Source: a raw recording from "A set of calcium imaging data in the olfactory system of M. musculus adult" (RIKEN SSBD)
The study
The collection holds in vivo two-photon GCaMP recordings from adult mice, covering sensory neuron cell bodies, their axon terminals in olfactory bulb glomeruli, and mitral/tufted cells. It compares activity during nasal airflow (natural breathing, artificial sniffing or continuous flow) and during odors at several dilutions.

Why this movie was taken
It is one trial of a series with guaiacol or acetophenone under periodic or continuous airflow. Here the label indicates guaiacol 1:1000 with periodic airflow, one artificial sniff per 0.6 s (inferred). The olfactory bulb is filmed; the signal is inferred to be mitral/tufted dendrites in glomeruli. GCaMP brightens when calcium rises; the variant is not recorded. Both panels show the same 509 x 24 µm strip, 0.66 µm per displayed pixel. Top: fluorescence (gray). Bottom: dF/F against the mean of 47-52 s: black no change, red +30%, yellow +80%, white +150% or more, blue -25%, cyan -50%. The 207 frames, 0.106 s apart, each average 3 scans and cover 47.0-68.8 s of a 76 s recording. Stimulus times are not recorded; onset near 54 s is inferred from other trials' signals. Blur and averaging limit fine detail. Motion and bleaching are not corrected, so shifts can mimic dF/F changes.

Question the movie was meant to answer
Does calcium along the strip change around the inferred odor time or with the sniff cycle, and if so where, when and in which direction?

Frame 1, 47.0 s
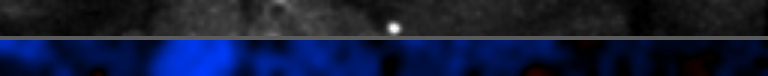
The strip crosses the input layer of the olfactory bulb, where each glomerulus gathers axons from sensory neurons expressing the same odorant receptor. These axons release glutamate onto mitral and tufted cell dendrites, while periglomerular and short-axon cells shape the output by inhibition. If the inferred labelling is right, GCaMP reports calcium entering those dendrites through synaptic receptors and voltage-gated channels. Other work shows that airflow alone can drive this circuit, because each sniff delivers odor and many sensory neurons also respond to mechanical pressure. The experiment asks how guaiacol changes activity already paced by artificial sniffs.

No odor is expected yet. One patch of neuropil about 55 µm wide, probably part of a glomerulus, sits roughly 25% or more below its own 47-52 s mean, while most neighbouring tissue is only slightly low. Its calcium must therefore run higher later in the baseline, so this is probably a trough in sniff-driven or spontaneous activity, although movement could contribute. A compact body about 9 µm across is much brighter than the neuropil yet near its mean, so its brightness alone does not indicate activity; it may be a strongly labelled soma. Dark gaps probably mark vessels or weakly labelled tissue between glomeruli.

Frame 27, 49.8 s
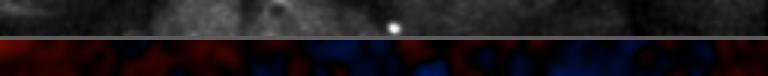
Before any expected odor, calcium in the glomerular neuropil already rises and falls about once every 0.6 s. The patch that was low at 47.0 s, its larger neighbour and the territory beyond the compact body peak together near 47.2, 47.8, 48.4, 49.0 and 49.6 s, with shared troughs between, and are falling back through their means at 49.8 s. The patch and neighbour swing within roughly ±20%, the territory beyond the compact body within about ±15%, and the streaked end within less than 10%. The trough I described at first is therefore not special to one patch, and it lasts only about 0.2 s.

The compact body and the tissue beyond the far dark gap change by only a few percent, and the borders stay in place, so calcium is a better explanation than sideways movement. The period matches the inferred artificial sniff, so airflow-driven receptor input probably excites the dendrites, with inhibition and calcium clearance ending each rise. Cycle lengths vary between about 0.54 and 0.64 s at this sampling, and peak heights differ from sniff to sniff, which suggests variable input to each glomerulus rather than a fixed response.

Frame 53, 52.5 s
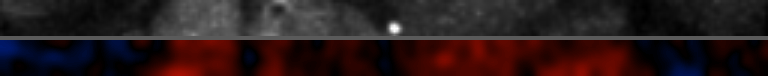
Still before the inferred odor onset, the glomeruli go through several more sniff-length calcium cycles, and the whole strip takes part to different degrees. Troughs fall near 49.9, 50.5, 51.1, 51.7 and 52.3 s, and peaks near 50.2, 50.8, 51.4 and 52.0 s. The larger neighbour repeatedly sinks about 17-22% below its mean and peaks at only +10-15%. The 55 µm patch has similar troughs, but its peaks shrink from about +24% to near +4% before it rises again at 52.5 s, so drive to a single glomerulus can fade and return over a few sniffs.

Shared timing with unequal amplitude suggests common airflow drive, weighted by each glomerulus's receptor input and local inhibition. Timing is not identical: tissue just before the far dark gap rises about 0.05 s ahead of the patch, and the streaked end slightly after it, probably because receptor types respond at different points in the sniff. That small lag can make the streaked end look opposed to its neighbours in a single frame. The compact body and tissue past the dark gap change by only a few percent in most cycles, arguing against uniform dimming. Any odor response must exceed these baseline swings.

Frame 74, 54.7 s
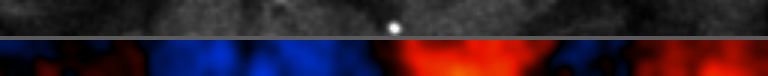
The glomeruli have stopped rising and falling together, probably because guaiacol has begun to reach the receptors that detect it. Until 54.4 s they keep the sniff rhythm almost in unison, with low calcium near 52.9, 53.5 and 54.1 s and peaks near 52.6, 53.2, 53.8 and 54.4 s, as expected if each sniff briefly excites the dendrites. The 55 µm patch reaches +25-30% at 53.2 and 53.8 s, so its earlier fading was temporary.

At 54.7 s the patch and its larger neighbour are about 13% below their means, as in an ordinary trough. Beyond the compact body, a domain about 90 µm wide instead climbs to about +30%, above its baseline maximum of +18%, and the previously quiet tissue past the dark gap rises to about +18%. The territory between these two stays near its mean or dips slightly, so it probably belongs to a separate glomerulus with different receptor input. Opposite changes within stable borders argue against movement, but one frame cannot distinguish a lasting odor response from shifted sniff timing.

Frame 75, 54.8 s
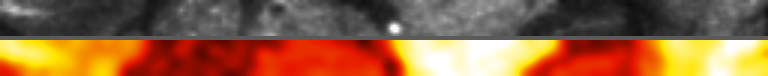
Guaiacol input now appears to drive a strong, nearly simultaneous calcium rise in several glomerular territories. In about 0.1 s, the domain beyond the compact body, which had started to rise first, jumps from about +30% to nearly +150%. The tissue past the dark gap reaches about +115%, and the streaked tissue at the opposite end about +70%. These rises far exceed the baseline swings, so shifted sniff timing alone no longer explains the divergence at 54.7 s.

Strongly tuned receptor neurons probably release a synchronous burst of glutamate as one sniff carries odor in, and dendritic depolarization then opens calcium channels. The larger neighbour and the intermediate territory before the dark gap reach about +30%, already above every baseline peak they showed, so they probably receive weaker odor input too. The 55 µm patch is at about +18%, still within its ordinary sniff range, so its odor input may be weak, late or checked by inhibition. Stable borders argue against movement, and such unequal jumps against uniform brightening, although scattered light may inflate dF/F in dim tissue.

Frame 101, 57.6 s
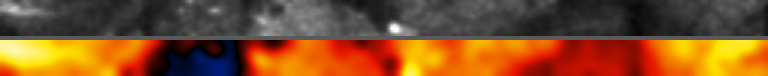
Guaiacol drives a calcium burst at every sniff, and neighbouring glomeruli handle the repeated input differently: the 55 µm patch adapts while its larger neighbour accumulates. Bursts peak near 55.0, 55.5, 56.2, 56.8 and 57.4 s. The strongly driven domain returns to about +150%, the display limit, at each and falls to about +35-60% between, so each sniff probably renews the glutamate input. The patch's peaks shrink from nearly +60% to +54, +36, +28 and +22%, and between them it falls to its mean or slightly below, as at 57.6 s; this is a declining sniff response, not steady suppression. The neighbour's peaks hold at about +60% while its troughs climb from +8% to about +35%. Glutamate input onto these dendrites can itself adapt or facilitate over successive inhalations (PMC8059884), so local inhibition is not required.

Small puncta inside the patch brighten at odor onset and keep pulsing strongly while the surrounding neuropil adapts, so they are probably separate odor-driven processes rather than a focus shift. By 57.6 s a structure beside the compact body and an oblique process near the dark hole in the neighbour also stand out.

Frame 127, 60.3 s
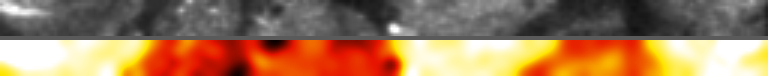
Guaiacol keeps driving the responsive glomeruli, and their dendrites are re-excited at each sniff. Five bursts peak near 57.9, 58.5, 59.1, 59.7 and 60.3 s. The domain beyond the compact body, the tissue past the dark gap and the streaked end reach about +130-150% each time and sink to roughly +30-60% between, a 0.6 s rhythm that matches the inferred sniff. Calcium stays raised in the troughs, probably because receptor input persists or calcium and GCaMP signals have not cleared before the next sniff. Similar peaks suggest little adaptation here, although the display limit could hide a small decline. The larger neighbour does adapt now: its peaks slip from about +55% to +36%.

The 55 µm patch cycles between about 10% below its mean and +25-30%. Its average is about +12%, compared with zero before odor, so weak odor excitation probably rides on its airflow-paced activity. The strongly driven domain rises about 0.07 s before the patch in every cycle, whereas the two rose together before odor. Odor-tuned receptor neurons therefore probably fire earlier in the sniff than the input that drives the patch.

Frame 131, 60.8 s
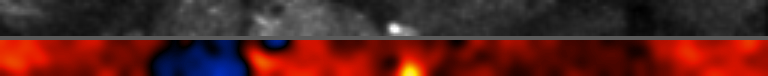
Guaiacol drive appears to have stopped, perhaps because the odor is ending. The strongly driven glomeruli decay after their 60.3 s burst and are not re-excited: by 60.8 s, when the domain beyond the compact body would usually be climbing again, it has fallen from about +130% to +12%, and the streaked end and the tissue past the dark gap to about +25%. These are lower than any earlier odor trough, though one missing burst cannot exclude a delayed sniff.

The fall itself is no faster than after earlier bursts, and takes about 0.2 s to drop by two thirds. Calcium clearance and indicator decay therefore probably set this pace, and the raised odor troughs were probably decays cut short by the next sniff. The 55 µm patch swings from +30% to about 7% below its mean, while its larger neighbour stays near +23%, so local inhibition or residual input probably differs between them.

The structure beside the compact body still holds about +75%, although the domain around it has emptied. It is probably a neighbouring cell or process with prolonged calcium, because the body itself has not moved. Odor-responsive juxtaglomerular cells cluster at glomerular borders (PMC3578271).

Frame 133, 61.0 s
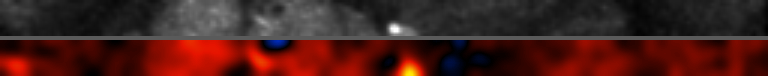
A sniff seems to have arrived without effective guaiacol: airflow-paced dendrites are re-excited while the strongly odor-driven glomeruli keep quieting. In about 0.2 s the 55 µm patch swings from about 7% below its mean, through about +10%, to +25%. That is about 0.65 s after its 60.3 s peak, close to one inferred sniff. Meanwhile the streaked end and the tissue past the dark gap sink to about +10%, and the domain beyond the compact body reaches its baseline.

During odor that domain rose before the patch, so its silence now makes odor removal likelier than a mere gap between sniffs. The larger neighbour slips from about +23% to +17% as the patch rises, so it no longer joins the sniff peak; its remaining calcium is probably residual excitation. Rebound from inhibition could add to the patch's rise. The puncta in the patch fade with the odor-driven glomeruli, which supports their being odor-driven processes.

The structure beside the compact body stays at about +60%, and the oblique process near the dark hole in the neighbour also remains bright, while the body and the hole keep their places. Prolonged calcium in these few structures is therefore likelier than a tissue shift.

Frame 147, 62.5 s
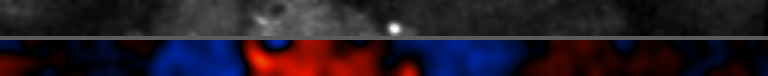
With guaiacol drive apparently gone, airflow-paced activity dominates again, but neighbouring glomeruli no longer peak together. The 55 µm patch peaks near 61.0, 61.6 and 62.2 s and dips near 61.3, 61.9 and 62.5 s, ending about 12% below its mean, so the 0.6 s sniff rhythm carries straight on from odor. Its larger neighbour does nearly the reverse, at about +23% near 61.3 and 61.9 s and only +6% at 62.2 s. Before odor the two moved together, so each sniff now seems to lower the neighbour's raised calcium. Sniff-evoked inhibition or a half-cycle delay in receptor input could produce this.

The strongly driven domain now sits about 5-10% below its mean, deepest at its centre, with sniff cycles less than half their former size. Lingering inhibition or receptor adaptation could cause this undershoot. The intermediate territory before the dark gap, which was only weakly driven, stays at about +5-10%, consistent with its being a separate glomerulus. The structure beside the compact body fades from about +60% to below +20%, several times slower than the glomeruli lost their odor signal, which fits slow calcium decay.

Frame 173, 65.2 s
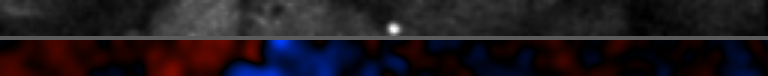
The odor's aftereffect is now draining out of the larger neighbour, while airflow-paced calcium continues in the 55 µm patch. The neighbour sinks from about +16% at 62.5 s to about +5% by 63.4 s and to about 7% below its mean at 65.2 s. Residual excitation probably ends and inhibition or receptor adaptation takes over, though focus drift could contribute. Its reversed sniff ripple shrinks as it drains, so that ripple was probably tied to the raised calcium rather than to a lasting change in input timing.

The patch peaks near 62.7, 63.4, 64.0, 64.6 and 65.2 s at about +8-15%, with dips of 8-18% between, so every 0.6 s cycle is present. The strongly driven domain follows the same cycles in miniature, from about 10% below its mean to just above it, and rises about 0.05 s after the patch. It led the patch during odor, so losing guaiacol removes its early drive and leaves weaker, later airflow input.

The structure beside the compact body fades to baseline by about 63.7 s, and the oblique process in the neighbour dims more slowly, both as expected for slow calcium decay.

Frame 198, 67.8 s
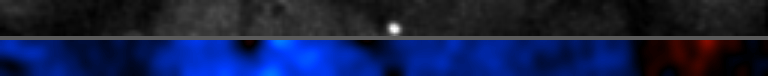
Airflow-paced excitation continues after the odor, but the larger neighbour sinks and hardly follows it. The 55 µm patch peaks near 65.2, 65.8, 66.4, 67.0 and 67.6 s and dips 11-19% below its mean between, ending near -19% at 67.8 s. Peak heights vary from about +5% to +22%, so the sniff rhythm is steady but the drive per sniff is not.

Glomeruli still differ in phase: at 65.6 s the intermediate territory before the dark gap is about +11%, while the strongly driven domain and the streaked end are low. It led the patch by about 0.05 s before odor as well, so this lead probably belongs to its receptor input rather than to the odor. By 67.8 s most territories are low together, but tissue past the dark gap is slightly raised.

The neighbour drifts from about 7% to about 22% below its mean, with only a few percent of ripple, compared with roughly ±20% before odor. Even at the patch's 67.0 s peak it stays about 13% low. Lingering inhibition or receptor adaptation could cause this; the patch's full swings argue against uniform bleaching, but local focus drift remains possible.

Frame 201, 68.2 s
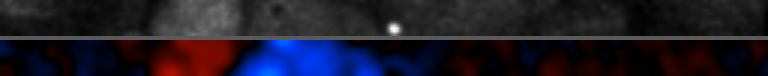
Another sniff probably reaches the glomeruli, and their dendrites leave the shared trough one after another rather than together. The intermediate territory before the dark gap is already near its mean by 68.0 s, while the 55 µm patch is still about 12% low. The patch then climbs fastest, crossing its mean just before 68.1 s and reaching about +13% at 68.2 s, when the strongly driven domain and the streaked end have also recovered. This order matches the small lead and lag these territories had before odor, and suggests that receptor input arrives at different times, with local inhibition possibly delaying some territories. The patch is high 1.2 s after its 67.0 s peak, or two inferred sniffs, in keeping with airflow pacing.

The larger neighbour stays about 20% low throughout, although before odor it rose with the patch. Airflow drive therefore returns without visibly re-exciting it, probably because of lingering inhibition or receptor adaptation. The stable border between them argues against sideways movement, but slow local focus drift could still lower its apparent calcium.

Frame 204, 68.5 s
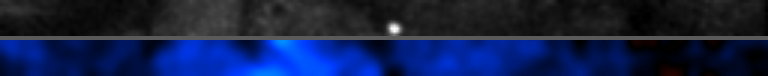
The sniff-evoked excitation ends and the glomeruli fall back into a shared trough, again in sequence. The intermediate territory before the dark gap, which led the rise, is already about 5% below its mean by 68.3 s, while the streaked end is still slightly raised. The 55 µm patch goes from about +13% to +6% at 68.3 s, then crosses its mean and reaches about 18% below it by 68.5 s, as the strongly driven domain and the streaked end fall too. Leading both up and down suggests that the intermediate territory receives its input earlier, so inhibition need not explain the order. This trough comes about 0.6 s after the one at 67.8 s, or one inferred sniff.

The larger neighbour barely moves, at about -23%, much as in its pre-odor trough at 51.1 s. It may simply be missing its sniff peaks, through weaker input or inhibition. Tissue past the dark gap stays near its mean, which argues against uniform dimming.

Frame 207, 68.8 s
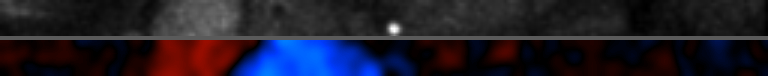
The next sniff probably re-excites the glomeruli in the same order as the last. The intermediate territory before the dark gap is already at its mean at 68.6 s, when the 55 µm patch is still about 8% low. The patch then jumps to about +13% within 0.1 s and holds near +15%, while the strongly driven domain and the streaked end pass their means only by 68.8 s. The patch crosses its mean about 0.6 s after its previous upward crossing, matching one inferred sniff. The same order held before odor, so a consistent difference in receptor input timing is likelier than chance variation, although local inhibition could still shape it.

The larger neighbour stays at about -22 to -25% through a second consecutive sniff, so it is indeed missing its peaks. Weakened receptor input or lingering inhibition could explain this; focus drift remains possible, but alone would not selectively abolish the rhythm. Its odor excitation has thus given way to a loss of visible airflow response, while the patch keeps its baseline-sized swings.

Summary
Each glomerulus pools axons from sensory neurons expressing one receptor, so its inferred mitral/tufted dendrites follow that receptor's input, shaped by local inhibition. Before odor (47.0-54.6 s), calcium cycled every 0.6 s within about ±30%, nearly in unison, most strongly in the 55 µm patch and its larger neighbour. At 54.7 s the domain beyond the compact body and tissue past the dark gap rose as other glomeruli dipped; by 54.8-54.9 s they and the streaked end reached about +140% or more. Until 60.3 s these territories burst at every sniff, falling to roughly +30-60% between. The patch's bursts adapted from nearly +60% to about +25%; the larger neighbour held about +60%, then declined to +36%. Bursts ceased after 60.3 s, probably as odor ended, and calcium fell within about 0.5 s. The patch kept its 0.6 s cycles. The strongly driven domain dipped slightly with smaller cycles, and the larger neighbour drained over seconds to 20-25% below its mean, almost without cycles.

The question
Yes, within the limits of inferred timing. Calcium rises at 54.7-54.9 s, most in the domain beyond the compact body, the tissue past the dark gap and the streaked end, and falls at 60.4-60.9 s. The rise far exceeds baseline swings and the borders stay put, so movement cannot explain it. Linking it to guaiacol rests on inferred timing and one trial, but acetophenone trials of the same strip leave the streaked end silent and drive the patch strongly, so the pattern depends on odor. Sniff coupling is well supported: a 0.6 s rhythm explains about 80-90% of the baseline variation in the responsive glomeruli, and two continuous-airflow trials of the same strip lack it before odor. No airflow record is available.

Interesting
1. The larger neighbour is excited by odor, shows a reversed sniff ripple as it drains, then sits 20-25% low and nearly unresponsive to airflow. In four acetophenone trials it also falls well below its mean after odor, and its airflow cycles vanish in the two with periodic flow, so focus drift is an unlikely cause. Receptor adaptation or lingering inhibition could explain it; suppression of odor-evoked mitral/tufted calcium usually accompanies reduced glutamate input (PMC8059884). Moderate to high confidence in the effect, low in the cause. Image axon terminals, extend recovery and block GABA receptors.

2. Sniff timing differs between glomeruli. The intermediate territory before the dark gap leads the patch by about 0.05 s before odor and after it, while the strongly driven domain moves with the patch before odor, leads by about 0.07 s during it and lags by about 0.05 s afterward. Odor-tuned input may arrive earlier in the sniff than airflow-driven input. Moderate confidence, as the lags are shorter than one frame. Align many trials to recorded airflow and compare terminals with dendrites.

3. A structure beside the compact body and an oblique process in the larger neighbour emerge during odor and outlast it by about 3 s or more, while the strongly driven glomeruli clear in about 0.5 s. They are probably juxtaglomerular cells or processes with prolonged calcium; the body and the nearby dark hole stay in place. Moderate confidence. Motion-corrected imaging at higher magnification and sparse labelling would identify them.

